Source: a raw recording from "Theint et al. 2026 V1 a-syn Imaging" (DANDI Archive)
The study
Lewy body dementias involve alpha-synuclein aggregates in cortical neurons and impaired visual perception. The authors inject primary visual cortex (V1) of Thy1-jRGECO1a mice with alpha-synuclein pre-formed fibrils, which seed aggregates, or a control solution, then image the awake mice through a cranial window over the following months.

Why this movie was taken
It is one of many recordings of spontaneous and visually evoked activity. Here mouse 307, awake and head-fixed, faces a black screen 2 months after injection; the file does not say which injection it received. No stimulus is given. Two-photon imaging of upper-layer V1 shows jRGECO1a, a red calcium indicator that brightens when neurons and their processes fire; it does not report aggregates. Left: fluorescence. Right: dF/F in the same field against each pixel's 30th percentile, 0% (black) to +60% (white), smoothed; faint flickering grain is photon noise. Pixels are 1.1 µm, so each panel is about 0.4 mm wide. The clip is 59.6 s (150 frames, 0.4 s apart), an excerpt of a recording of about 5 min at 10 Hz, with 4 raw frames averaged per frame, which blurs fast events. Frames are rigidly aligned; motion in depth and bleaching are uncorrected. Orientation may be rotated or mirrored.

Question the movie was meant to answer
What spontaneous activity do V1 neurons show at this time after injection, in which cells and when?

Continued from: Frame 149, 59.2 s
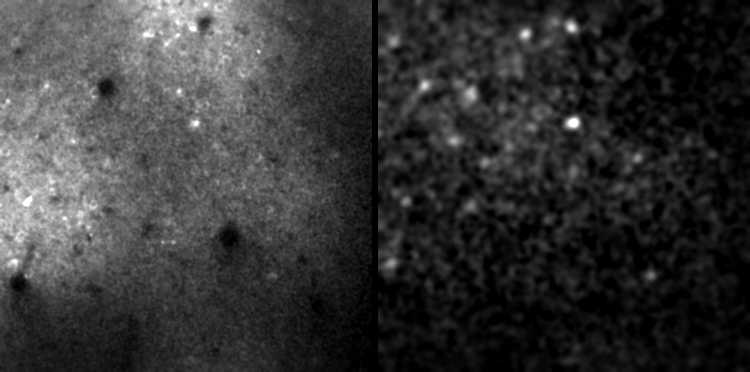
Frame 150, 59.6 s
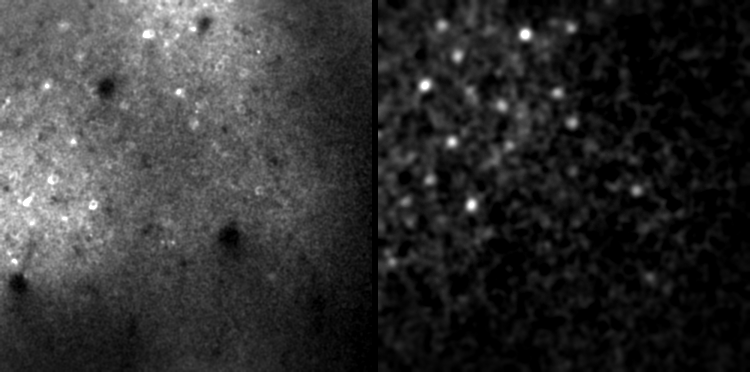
V1 ends the clip with about 15 compact sources in dF/F, most of them in the upper-left half of the field and roughly half the number seen at 24.8 s. The four strongest were already weakly visible at 59.2 s and brighten in place, one of them about 60 µm from the upper-edge vessel. Regional input or arousal could have recruited these neurons together, but such a count is only at the edge of what chance overlap would give. Meanwhile the cell that was brightest has dimmed to about half, consistent with calcium decay after a short burst.

Several of these cells show as clear rings in fluorescence, including the one behind a strong dF/F spot in the left-hand tissue. Vessels and fine dark structures are unchanged, so these are probably neurons filling with calcium rather than coming into focus. Diffuse dF/F falls slightly as the somata brighten, as it did just after the peak of the earlier population event. The clip stops before decay can be followed, and without the injection identity this pattern cannot be linked to alpha-synuclein.

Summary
Upper-layer V1 pyramidal neurons fire spikes that admit calcium and brighten jRGECO1a in somata and processes. Recurrent input, thalamic drive and arousal could each set which cells fire when no stimulus is shown. For most of this minute, activity was sparse: typically about five cells were active in a frame, most for under a second. Many sites flared again later, such as a cell near the central vessel (5.6-8.0, 12.4, 39.2 and 45.6 s) and a soma in the bright tissue (20.0 and 22.0 s).

One episode stands apart. From 24.8 to 25.6 s, 23 to 28 sources across the whole field were active, neuropil peaked at 24.8 s, and near-silence followed by 26.4-26.8 s. Smaller co-activity appeared at 3.6, 23.6, 37.6, 50.4 and 52.4-52.8 s, and about 15 mostly upper-left sources were active as the clip ended.

The diffuse neuropil signal also dropped briefly across the field (9.2, 10.8, 21.2, 22.4, 26.8, 33.6, 34.8, 46.0-46.4 and 48.4 s). Static puncta, vessels and dark structures kept their brightness or contrast, so these are probably lulls in shared activity rather than dimmer illumination or large movements in depth, though small movements cannot be excluded.

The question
The movie largely answers it. Spontaneous activity is mainly sparse, brief and shifting among single cells or small groups, on a neuropil signal that rises and falls across the field. Active cells are more numerous when neuropil is high (correlation about 0.5) and rare in the lulls: one or two, against about seven otherwise. The clearest single-cell examples are a compact cell at 0.0 s and a soma in the bright left-hand tissue at 22.0 s, bright in fluorescence and dF/F. The 24.8 s event exceeds the overlap expected if cells fired independently; the final frame is borderline. Averaging to 0.4 s blurs spike timing and order. The clip cannot show whether alpha-synuclein altered this activity: the injection is unknown, aggregates are unlabelled, and similar neuropil fluctuations occur in this mouse at 1 month and in another mouse, whose injections are also unstated. In another study, striatal fibril seeding raised spontaneous activity in somatosensory cortex after nine months (PMC8643497).

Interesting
1. The population event is followed by a neuropil signal about 20% below its peak. Inhibition, afterhyperpolarization or loss of input could each cause this rebound. The sequence is visible, but with one such event a causal link is a guess. Checking further events in the full recording, with interneurons labelled in a second channel, would test it.

2. One compact source about 45 µm from the upper-left vessel brightens in several of the deepest lulls (9.2, 26.8, 33.6, 46.0 and 48.4 s), in absolute fluorescence too. It may be a cell that fires when its neighbours are quiet, or a structure brought into focus by a small movement. Confidence is low. Depth tracking with a calcium-insensitive marker would separate these.

3. An elongated structure in the brightest left-hand tissue is visible throughout with little matching dF/F, dimming somewhat at 40.4 and 46.0-46.4 s. It could be indicator accumulated in lysosomes, autofluorescent material or an unusually loaded process. I am fairly confident it is not simply firing, but unsure of its identity. Spectral imaging and matched histology for LAMP1 and phosphorylated alpha-synuclein could identify it.

